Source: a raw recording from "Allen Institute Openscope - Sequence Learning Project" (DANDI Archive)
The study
Head-fixed mice on a running wheel passively watch three 2 s natural movie clips (A, B, C: greyscale close-ups of mice and their surroundings) while four visual cortical areas are imaged at two depths each. Random-order sessions come before and after training sessions, in which A-B-C repeats for 50 min, followed by 20 min of random order. The collection was made to test whether cortical neurons come to predict a learned sequence, and whether this is common to several areas.

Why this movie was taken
It is one of many recordings, not chosen for its content and possibly uneventful. It covers repeats 75-85 of 500, 7 min into a training session with two earlier ones on record. Awake female mouse 688425, 148 days, Cux2-CreERT2;Camk2a-tTA;Ai93; lateromedial visual cortex (LM), 175 µm deep. GCaMP6f in upper-layer excitatory neurons brightens when a cell fires. Left: fluorescence. Right: same field as dF/F against each pixel's clip median, 0 to +71%. 1.2 µm pixels; 142 frames, about 0.42 s apart, each averaging 4 raw frames; motion-corrected, smoothed. Flickering speckle is noise; the authors' cell segmentation failed here. Clips run back to back: A starts at 2.8 s and about every 6 s after, then B, then C. Mean running speed per 3 s is 0-6 cm/s.

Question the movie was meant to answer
Which cells, if any, change brightness, when, and does this relate to clip, sequence position or running?

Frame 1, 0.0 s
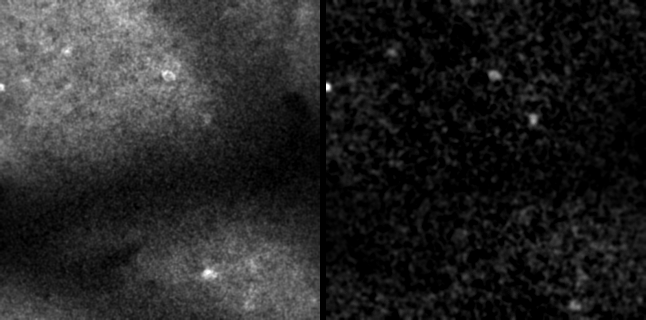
This is layer 2/3 of area LM, a higher visual area that receives strong input from primary visual cortex. Its excitatory cells respond to features of the visual scene while local inhibition keeps firing sparse, and running and arousal can change their gain. When a cell fires, calcium enters and GCaMP6f brightens within tens to hundreds of milliseconds, then fades over several hundred, so each frame blends current and very recent spiking. The experiment asks whether repeating A-B-C makes these cells respond to sequence position or expectation as well as to the images.

Clip B is playing now, by the stated timing, and only a handful of cells are above their own median. The cell at the left edge is strongest; a ring-shaped soma in the upper patch, a neighbour beyond it and a cell near the bottom are moderately raised, and one in the upper left weakly. The ring fits GCaMP kept out of the nucleus. The brightest soma in the lower patch shows almost no dF/F, so its brightness is a steady baseline rather than a burst. The broad dark bands are probably shadows of overlying blood vessels, which hide cells there. One frame cannot link this activity to clip B, sequence or running.

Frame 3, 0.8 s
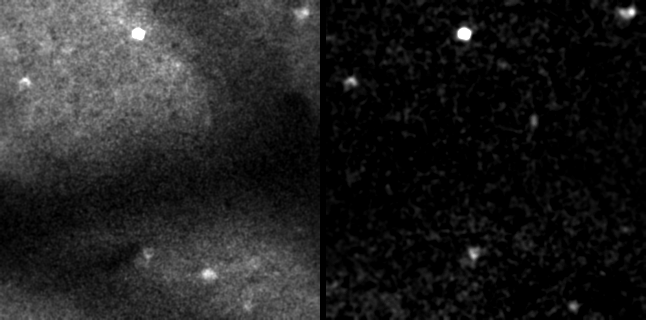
Firing is passing from one small set of layer 2/3 cells to another as clip B ends, with little overall change in the surrounding neuropil. The left-edge cell and the ring-shaped soma have faded. The cell near the bottom and the one at the margin of the upper patch brightened sharply at 0.4 s, then were dim again by 0.8 s, as expected for a few spikes followed by GCaMP6f decay. A cell just inside the left edge and one or two in the top corner came on at 0.4 s and remain raised. By 0.8 s a soma high in the upper patch has gone from undetectable to the strongest signal, probably a burst, and a cell beside the dark band in the lower patch has joined it.

This staggering would fit cells tuned to different moments of the clip better than a shared arousal or running boost. The strong soma appears right at the B-to-C switch, so late B, C onset, anticipation or spontaneous firing are all possible until the sequence repeats.

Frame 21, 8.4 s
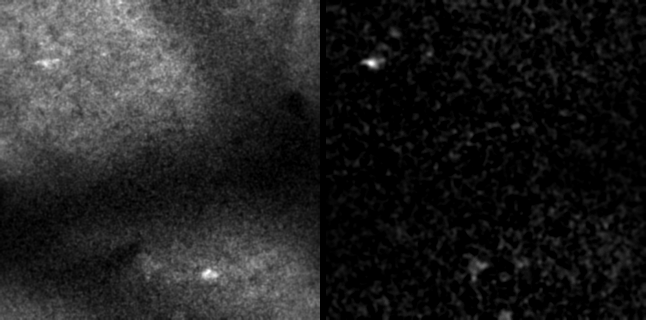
The layer 2/3 population is starting to look stimulus-locked: different cells fire in turn, and several return about 6 s later, at nearly the same point in A-B-C. The high upper-patch soma is silent from 1.7 s through late B, then saturates again at 6.7 s, as C begins, and is fading by 7.6 s; the lower-patch cell beside the dark band returns with it. The bottom and top-corner cells burst just before, at 6.3 s, matching their activity at 0.4 s. Three upper-left cells active at 2.1 s, in mid-C, are all raised again at 8.0 s, one only weakly; one of them peaks now, after the strongest has faded.

Clip A engages other cells: one with visible processes and one at the far edge of the lower patch at 2.9-3.4 s, a left-edge cell at 3.8-4.2 s, then a neighbour of the steady soma at 4.6 s.

This recurrence makes purely spontaneous firing less likely for the repeaters. Tuning to particular scenes, probably from visual drive, is the simplest explanation, but fixed order leaves sequence position or anticipation possible. Without a field-wide rise, a shared running boost has little support.

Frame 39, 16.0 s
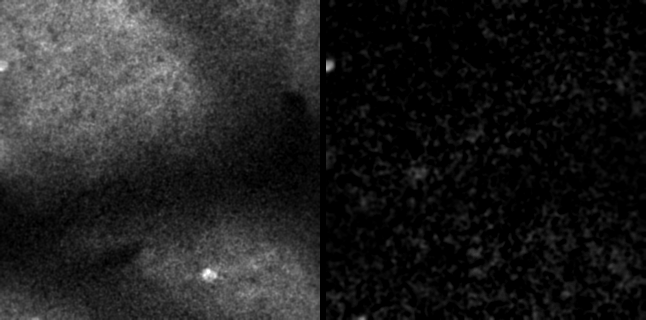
Layer 2/3 is replaying much the same order of sparse activity, which strengthens the case for stimulus-locked firing. In clip A, the process-bearing cell and the far-edge lower-patch cell peak at 9.3 s and are fading by 9.7 s, and the left-edge cell follows at 10.1 s. At the A-to-B switch, at 10.9 s, a neighbour of the steady soma fires strongly with somata in both patches; it lies on the opposite side of that soma from the cell active at 4.6 s. In B, the ring-shaped soma fires at 11.4-11.8 s and the margin cell by 12.2 s. As C begins, the high upper-patch soma saturates again at 13.0 s with the cell beside the dark band, so their weak signals at 13.5 s are decaying tails.

Response size varies more than timing: the upper-left cells return at 13.9-14.3 s but more weakly. The early-A pair fires again at 15.1 s and is near baseline by 16.0 s, when the left-edge cell leads, so order within A holds too.

Each cell probably receives strong input from particular clip features, with local inhibition limiting co-activation. The constant order still cannot separate this from learned expectation, and the neuropil shows no broad running-like boost.

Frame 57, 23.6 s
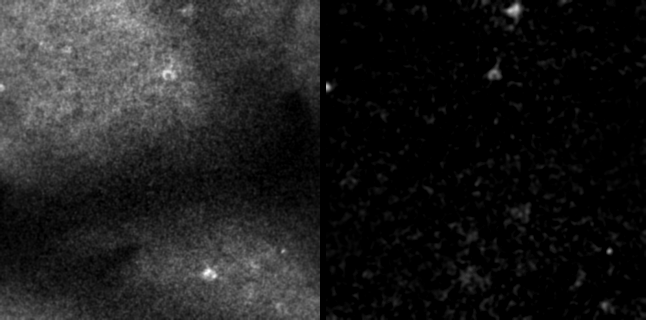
Layer 2/3 keeps a repeatable, clip-B-linked ensemble. The ring-shaped soma, active in B earlier, saturates at 17.7-18.1 s and is fading at 18.5 s, is silent through C and A, then is moderately on again now, 0.8 s into the next B. A short process now shows with it, probably a proximal dendrite filled by the same calcium signal. At 18.5 s, late in B, its fading signal overlaps the upper-patch margin cell, a cell near the bottom, one just inside the left edge and a strong top-corner cell, the group seen at 0.4 s, three cycles earlier. The high upper-patch soma and its dark-band partner then burst at 18.9 s, as C begins, for the fourth time in four cycles.

At 19.8 s, in C, upper-left cells take over. At 21.0 s, just into A, the far-edge lower-patch cell and the process-bearing cell jump from baseline to strong activity. Having been silent one frame earlier, they suit fast drive by early A better than late-C input, although fixed order still leaves an expectation of that scene possible. Switching among small groups without a neuropil-wide rise still argues against a shared running boost.

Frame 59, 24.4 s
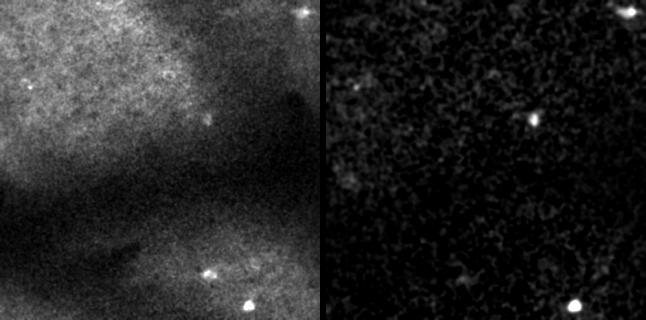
Layer 2/3 appears to be stepping through an order of firing within clip B itself, not just repeating a B-versus-other-clips response. At 23.6 s, the left-edge cell, the ring-shaped soma and a cell at the top were active; by 24.0 s they are fading or near baseline as the upper-patch margin cell begins to rise. At 24.4 s, about 1.6 s into B, the margin cell is strong and the bottom and top-corner cells have jumped from little or no signal, probably with short bursts. A cell inside the left edge joins weakly. This resembles the late-B group at 18.5 s and 0.4 s, although the ring soma, active with it at 18.5 s, is now almost silent, so cells vary in timing or strength across repeats.

Tuning to successive scenes remains the simplest reading. The upper-patch neuropil shows a faint diffuse rise, but one frame cannot separate shared input from noise.

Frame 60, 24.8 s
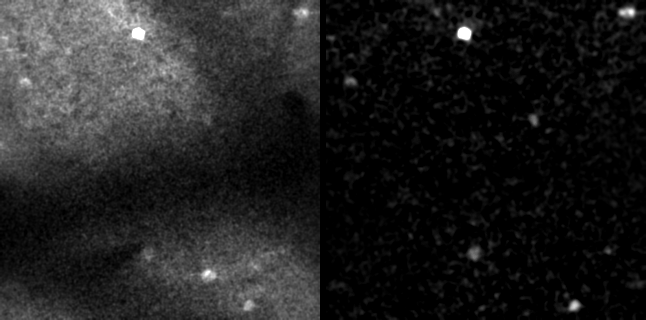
Layer 2/3 hands activity from its late-B group to the B-to-C transition cells, closely repeating the handover at 0.4-0.8 s, four cycles earlier. The high upper-patch soma goes from baseline to the strongest response within one frame, probably through a burst. The cell beside the dark band in the lower patch rises with it, more weakly. Meanwhile the margin and bottom cells fade, as expected if spiking has slowed and GCaMP6f is decaying; the top-corner cell remains active. A faint crescent of cytoplasmic signal near the left edge may belong to a neighbour of the cell seen there at 24.4 s.

The strong soma has saturated at every C so far, so its smaller signal at 13.5 s was the tail of such a burst. Because visual input takes time to reach LM, a rise this close to the switch could reflect late-B scenes or anticipation as well as C onset. The faint neuropil rise has gone, so it gives no support to a sustained running or arousal boost.

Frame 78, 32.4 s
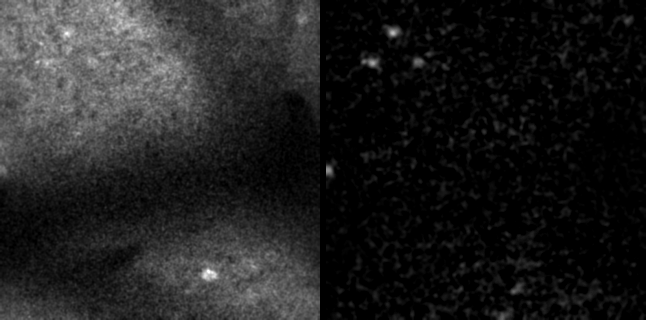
Layer 2/3 of LM has run through another full cycle, and most of its small ensembles return on cue. In C, at 26.1 s, upper-left cells are active and the high upper-patch soma has fallen to baseline, so its burst is brief. In A, at 27.3 s, the early-A pair, the far-edge lower-patch cell and the process-bearing cell, is weak, while a cell near the left edge that was silent in the four earlier A clips fires strongly, so a different subset can dominate the same scene. Late in A, a second neighbour of the steady soma fires weakly; its usual A-to-B neighbour, the corner cell and a saturating upper-patch soma follow at 29.0 s. In B, at 29.9 s, the ring soma, left-edge cell and top cell fire together, as at 23.6 s. At 30.7-31.1 s, as C begins, the high soma saturates and the cell beside the dark band returns, now with a cell beyond the upper patch. All three upper-left cells peak at 32.0 s and are fading at 32.4 s.

This supports scene-locked drive with variable gain and membership, although fixed order still allows learned sequence coding. Without a clear, lasting neuropil rise, a running boost remains unsupported.

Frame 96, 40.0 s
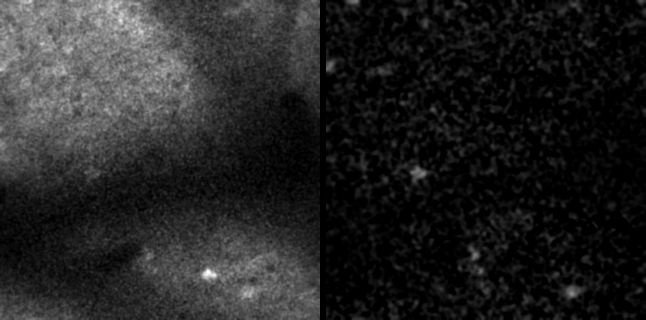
Layer 2/3 runs its order once more, but clip A now draws alternative ensembles on successive repeats. In the first A, the cell near the left edge saturates at 33.2-33.7 s with another cut by the edge, while the far-edge lower-patch cell and the process-bearing cell stay near baseline. In the next, at 39.1 s, that early-A pair is back and the near-left-edge cell is silent. A change in gaze, local competition or internal state could switch the input; the movie reports none of these.

The B-to-C cells look less exclusive: the high upper-patch soma saturates at 37.0 s with its dark-band partner, yet is also moderately active in A at 33.7 s, and its partner is weakly raised in A at 40.0 s. They may share input from a feature present in both clips, or be firing spontaneously.

Other responses recur: the steady soma's usual A-to-B neighbour (34.9 s), the margin cell with an unusually weak ring soma (36.2 s), and all three upper-left cells at 37.9-38.3 s, of which only one is still clear at 38.7 s. Fixed order still leaves expectation possible, and no clear neuropil surge suggests running.

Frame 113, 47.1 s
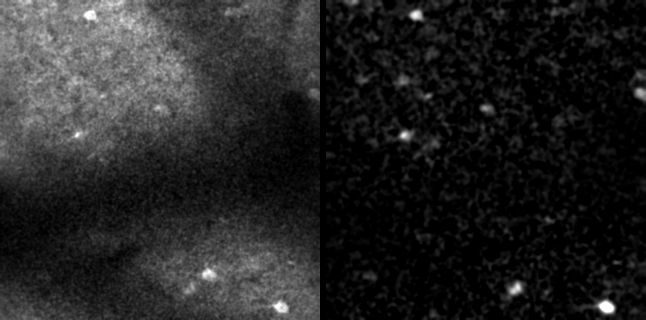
Layer 2/3 calls up nearly the same ensemble at two successive A-to-B switches. At 41.2 s and again now, each under half a second into B, the lower-patch corner cell fires strongly, with a cell at the top, one in the upper patch and one at the far margin. Gain and onset vary within the group: the upper-patch soma was strong at 40.8-41.2 s but is moderate now, while the steady soma's neighbour peaked moderately at 40.8 s, before the others, and is strong now.

In between, the ring soma bursts at 41.6 s and the margin and left-edge cells late in B (42.1-42.5 s); the high upper-patch soma saturates as C begins (42.9 s), and upper-left cells follow. In A, the near-left-edge cell dominates again and the far-edge lower-patch cell is silent. At 45.9 s what appears to be the high soma and its dark-band partner are weakly raised again, making a feature shared by A and C likelier than chance firing.

The near-left-edge cell is weakly on at 44.6 s, before A's nominal start, and saturating by 45.4 s. This could be anticipation, but late-C drive or frame averaging across the switch are equally possible. No clear neuropil surge suggests running.

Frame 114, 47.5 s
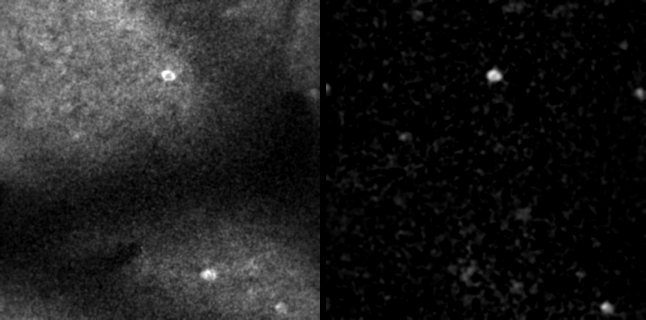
Layer 2/3 passes activity from the A-to-B switch ensemble to the ring-shaped soma, which goes from undetectable to the field's strongest response, probably through a burst of spikes. Its signal rises between about 0.3 and 0.7 s into B, matching its activity at 17.2 s and 23.6 s. A dark centre confirms that GCaMP remains excluded from the nucleus. The left-edge cell, its partner at 23.6 s, is only faintly raised, so membership again varies.

The top cell and the steady soma's neighbour lose nearly all their signal, and the upper-patch soma fades to weak, as expected for GCaMP6f decay once spiking stops. The corner and far-margin cells fade less, perhaps because they spiked later or more.

The ring soma's delayed onset suits drive by an early-B scene better than anticipation of the switch itself, though expectation of that scene remains possible. Only select cells gain signal, so a running-wide boost remains unsupported.

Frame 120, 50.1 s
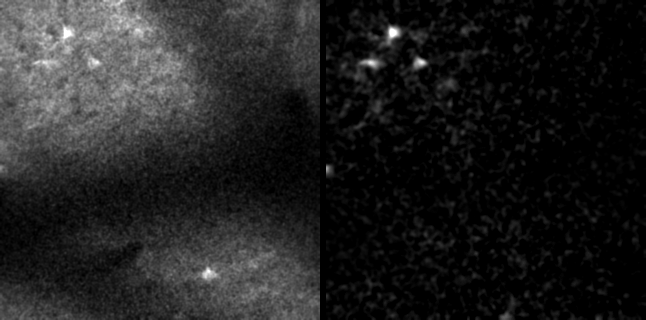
Layer 2/3 steps through its late-B, B-to-C and mid-C groups in the order seen around 24 s, which strengthens scene-locked firing. The ring soma holds through 48.0 s and then decays, while the margin cell starts faintly, peaks at 48.4 s and fades; the top-corner cell rises with it but peaks one frame later. The bottom cell joins only weakly.

At 48.8 s, at the nominal switch, the high upper-patch soma jumps from undetectable to saturating, with its dark-band partner and a near-left-edge cell. It stays saturated at 49.2 s, is moderate at 49.6 s and gone by 50.1 s. This probably reflects a burst followed by calcium clearance and GCaMP6f decay, supporting the idea that its weaker C signals were tails. Late-B drive, anticipation and rapid C-onset drive remain possible.

About 1.2 s into C, all three upper-left cells are strong; only one was faint just before. Shared input would explain their co-firing. The slight diffuse rise around them looks local, perhaps active processes or noise, so a field-wide running boost remains unsupported.

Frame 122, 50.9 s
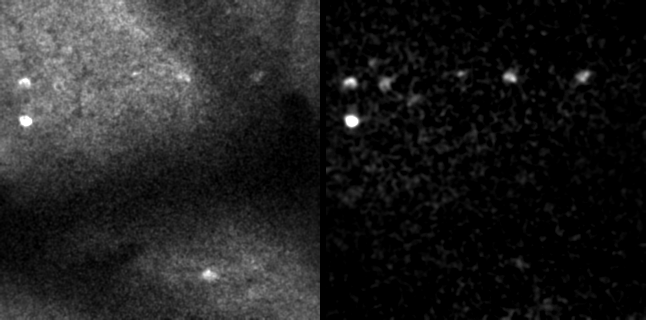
Layer 2/3 hands activity from its late-C cells to a new group at the C-to-A switch. The three upper-left cells decay unequally: two are weak by 50.5 s, while the third stays moderate, suggesting later or more spikes, and all are near baseline by 50.9 s.

Two cells near the left edge now lead. The lower one jumps from undetectable to saturating within a frame, probably through a burst; it is the same cell that led at this switch around 33 and 45 s. The upper one was already faintly raised at 50.5 s, as was a cell beyond the upper patch, before both strengthened. A cell at that patch's margin joins from near baseline, with weaker neighbours.

Those faint early rises suit late-C scenes or anticipation of A better than A-onset drive alone, though frame averaging blurs onset. The saturating cell's timing fits any of these. The neuropil shows no clear broad rise, so selective input remains likelier than a running boost.

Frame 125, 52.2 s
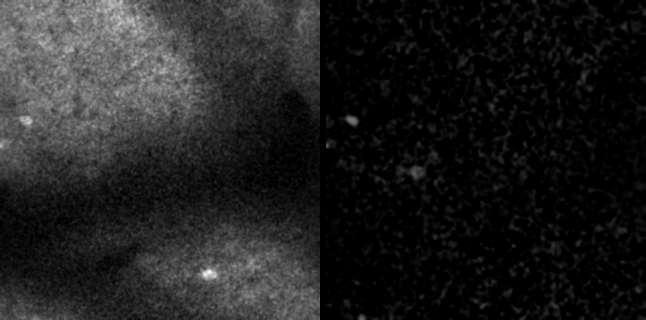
Layer 2/3 narrows from a broad group at the C-to-A switch to almost no activity by mid-A. The lower near-left-edge cell stays saturated through 51.7 s and is only moderate by 52.2 s, so it probably kept spiking into A, then stopped and its GCaMP6f signal decayed. Its upper neighbour and the cell beyond the upper patch fade by 51.3 s, and the patch-margin cell is already near baseline, suggesting briefer firing. A cell cut by the left edge appears about 0.5 s into A and fades in step with the lower cell; the two fired together in A at about 33 and 45 s as well, perhaps through shared early-A input.

Faint branching signal at the top, probably dendritic, lasts one frame. A weak soma-sized signal at the upper patch's lower border at 52.2 s matches one seen 1.1-1.5 s into several earlier A clips (10.1, 21.9, 34.1, 40.0 s), so it is probably a weak mid-A cell.

The far-edge lower-patch cell and the process-bearing cell are silent, as on the other repeats when the left-edge pair fired strongly, so two ensembles seem to alternate in A rather than fail at random. The left-edge cell's delay favours early-A scenes over anticipation of the switch; no broad rise suggests a running boost.

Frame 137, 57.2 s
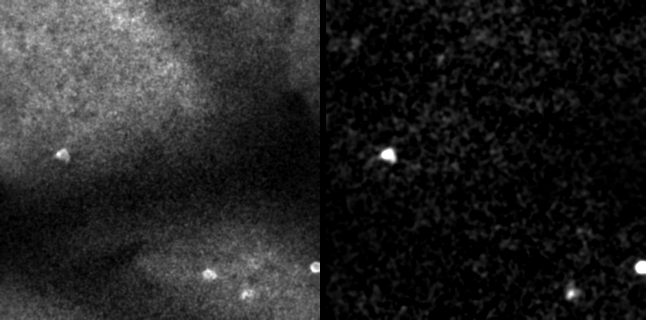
Layer 2/3 recovers from its near-silence in mid-A and runs its usual order again. At 52.6-53.0 s, around the start of B, the A-to-B ensemble returns: two upper-patch somata, the steady soma's usual neighbour, the lower-patch corner cell and a faint top cell. All are dim by 53.9 s, when the left-edge cell is strong but the ring soma, which peaked only moderately at 53.4 s, is weak.

The high upper-patch soma saturates at 54.7 s, in a frame that spans C's nominal start if its label marks the frame's beginning, and still does at 55.5 s. Over ten repeats its rise has kept the same time relative to this switch to within about 0.1 s, so it is tightly locked there, but the frame timing cannot say whether the first spikes come just before or just after C appears. At 56.0 s one upper-left cell is strong with two weaker companions, fading by 56.4 s.

In A, at 57.2 s, the far-edge lower-patch cell and the process-bearing cell at the upper patch's lower border both saturate, with a lower-patch neighbour, while the near-left-edge cells of the previous A stay silent. The early-A ensemble has thus swapped back. Selective visual drive still fits better than running.

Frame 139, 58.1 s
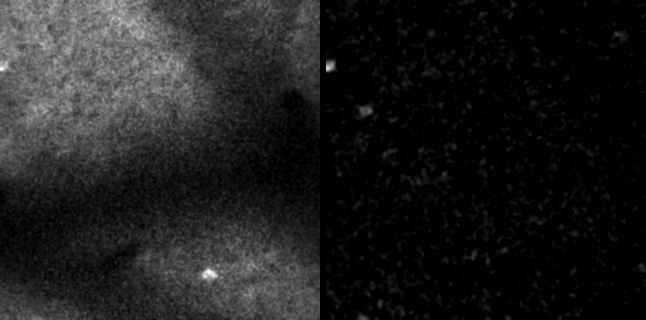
Layer 2/3 is ending its early-A burst and handing over to a sparser mid-A group. The process-bearing cell at the upper patch's lower border falls from saturating to moderate by 57.6 s and to baseline by 58.1 s, and the lower-patch neighbour is already near baseline at 57.6 s. The far-edge cell stays strong one frame longer, then leaves only a trace, so it probably spiked later or more. None re-fires, as expected when brief input ends and GCaMP6f decays.

At 58.1 s, about 1.3 s into A, a cell cut by the left edge comes on from near baseline, with a weaker cell just inside it. The same left-edge cell fired at nearly this point in A at 3.8, 10.1, 16.0, 21.9 and 33.7 s, with the inner cell beside it at 10.1 s, so a mid-A scene probably drives both. The left-edge cell seen last cycle is another one, about 90 µm away, that fires earlier in A. Mid-clip onset gives no particular support to anticipating a switch, and the neuropil shows no rise suggesting a running boost.

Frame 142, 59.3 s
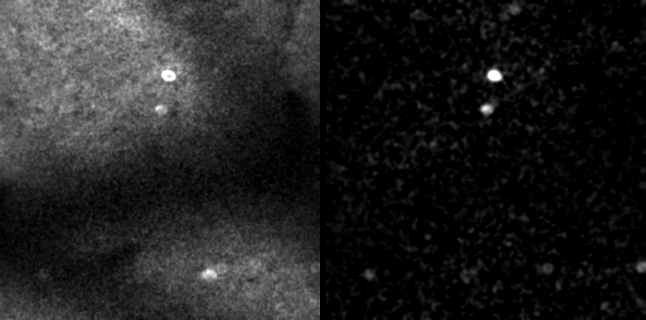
Layer 2/3 moves from mid-A activity through a brief lull into its B sequence, again handing over from the A-to-B switch group to the ring-shaped soma. By 58.5 s the left-edge cell has nearly lost its signal and the cell just inside it is fading, so their mid-A firing was brief. At 58.9 s, about when B begins, an upper-patch soma comes on from baseline with weaker lower-patch cells. Among these, the steady soma's neighbour last clearly active at 4.6 s is moderate, while its usual A-to-B neighbour, on the other side, is only faint. This resembles the ensemble at earlier switches, though a strong corner cell is missing.

By 59.3 s, about 0.5 s into B, the ring soma jumps from undetectable to saturating, probably through a burst, matching its delay at 47.5 s. Its weak response last cycle therefore looks like variable gain rather than lost tuning. The upper-patch soma stays raised, suggesting continued spiking, while the steady soma's neighbours fade and a weak signal appears closer to that soma.

The delay favours an early-B scene over the switch itself, but fixed order cannot exclude expectation. No clear neuropil rise suggests a running boost.

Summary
Layer 2/3 excitatory neurons in LM probably combine visual input from primary visual cortex with local recurrent input, while inhibition keeps firing sparse. GCaMP6f makes each burst a quick rise and slower fade. Small groups of cells took turns through A-B-C, and most returned about 6 s later. Sparse, well-timed firing episodes with variable gain are also known from V1 during repeated natural movies (PMC8397750).

Early A drew one of two ensembles: the far-edge lower-patch cell with a process-bearing cell (3.4, 9.3, 15.1, 21.0, 39.1, 57.2 s), or two cells near the left edge (33.2, 45.4, 51.3 s), with a mixture at 27.3 s. A left-edge cell often followed in mid-A (10.1, 58.1 s). An upper-patch soma, the steady soma's usual neighbour and a corner cell marked the A-to-B switch, with varying membership. The ring-shaped soma followed in B, then the margin, bottom and top-corner cells. The high upper-patch soma marked all ten B-to-C switches, usually with its dark-band partner, and upper-left cells mid-to-late C (32.0, 38.3, 50.1 s).

Response strength varied: the ring soma was moderate at 53.4 s but saturating at 59.3 s. Mid-A was nearly silent at 52.2 s.

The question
The movie answers this partly. Of the 40 sites with the largest signals, 30 repeat at a fixed point of the 6 s cycle more reliably than their own shuffled cycles. The same test finds none of 40 in a random-order recording from another mouse and area, and 23 of 40 in another LM recording with fixed order.

It cannot separate clip from sequence position, because the order never changes. Scene-driven firing is the simplest explanation. The high soma's rise is locked to the B-to-C switch within about 0.1 s, but the frame timing cannot show which side of the switch it starts on. Faint rises before A (50.5 s) leave late-C drive or anticipation possible.

Running speed was low (0-6 cm/s) and known only as 3 s means. Upper-patch neuropil (r 0.51) and the mean of the cells (r 0.42) track it loosely, but lower-patch neuropil does not, and shifting the speed trace in time gives equally large values, so no running effect is shown. Neuropil stayed within about 5% of its median; cell-specific modulation could be missed.

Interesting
1. The two early-A ensembles exclude each other: over ten repeats the far-edge cell and the near-left-edge cell have peak responses correlated at -0.91. Running does not explain the swap; gaze shifts, local competition or internal state might. Confidence: high that it happens here, low for cause, since the pair was picked after seeing the data. Test: align all 500 repeats with eye position and pupil size, then silence one ensemble holographically.

2. The high upper-patch soma bursts at every B-to-C switch but also seems weakly active in A with its dark-band partner (33.7, 45.9 s). One image feature shared by the clips could drive both; chance firing is the alternative. Confidence: high for the C burst, low to moderate for A. Test: use raw frames for its onset, and compare responses when C follows A, B or C in random-order sessions.

3. The brightest lower-patch soma stays bright with little dF/F while cells on either side of it respond. It could be tonically active, strongly expressing GCaMP, or unhealthy with indicator in its nucleus. Confidence: high for steadiness, low for cause. Test: high-resolution z-stack, varied stimuli, and targeted electrical recording.

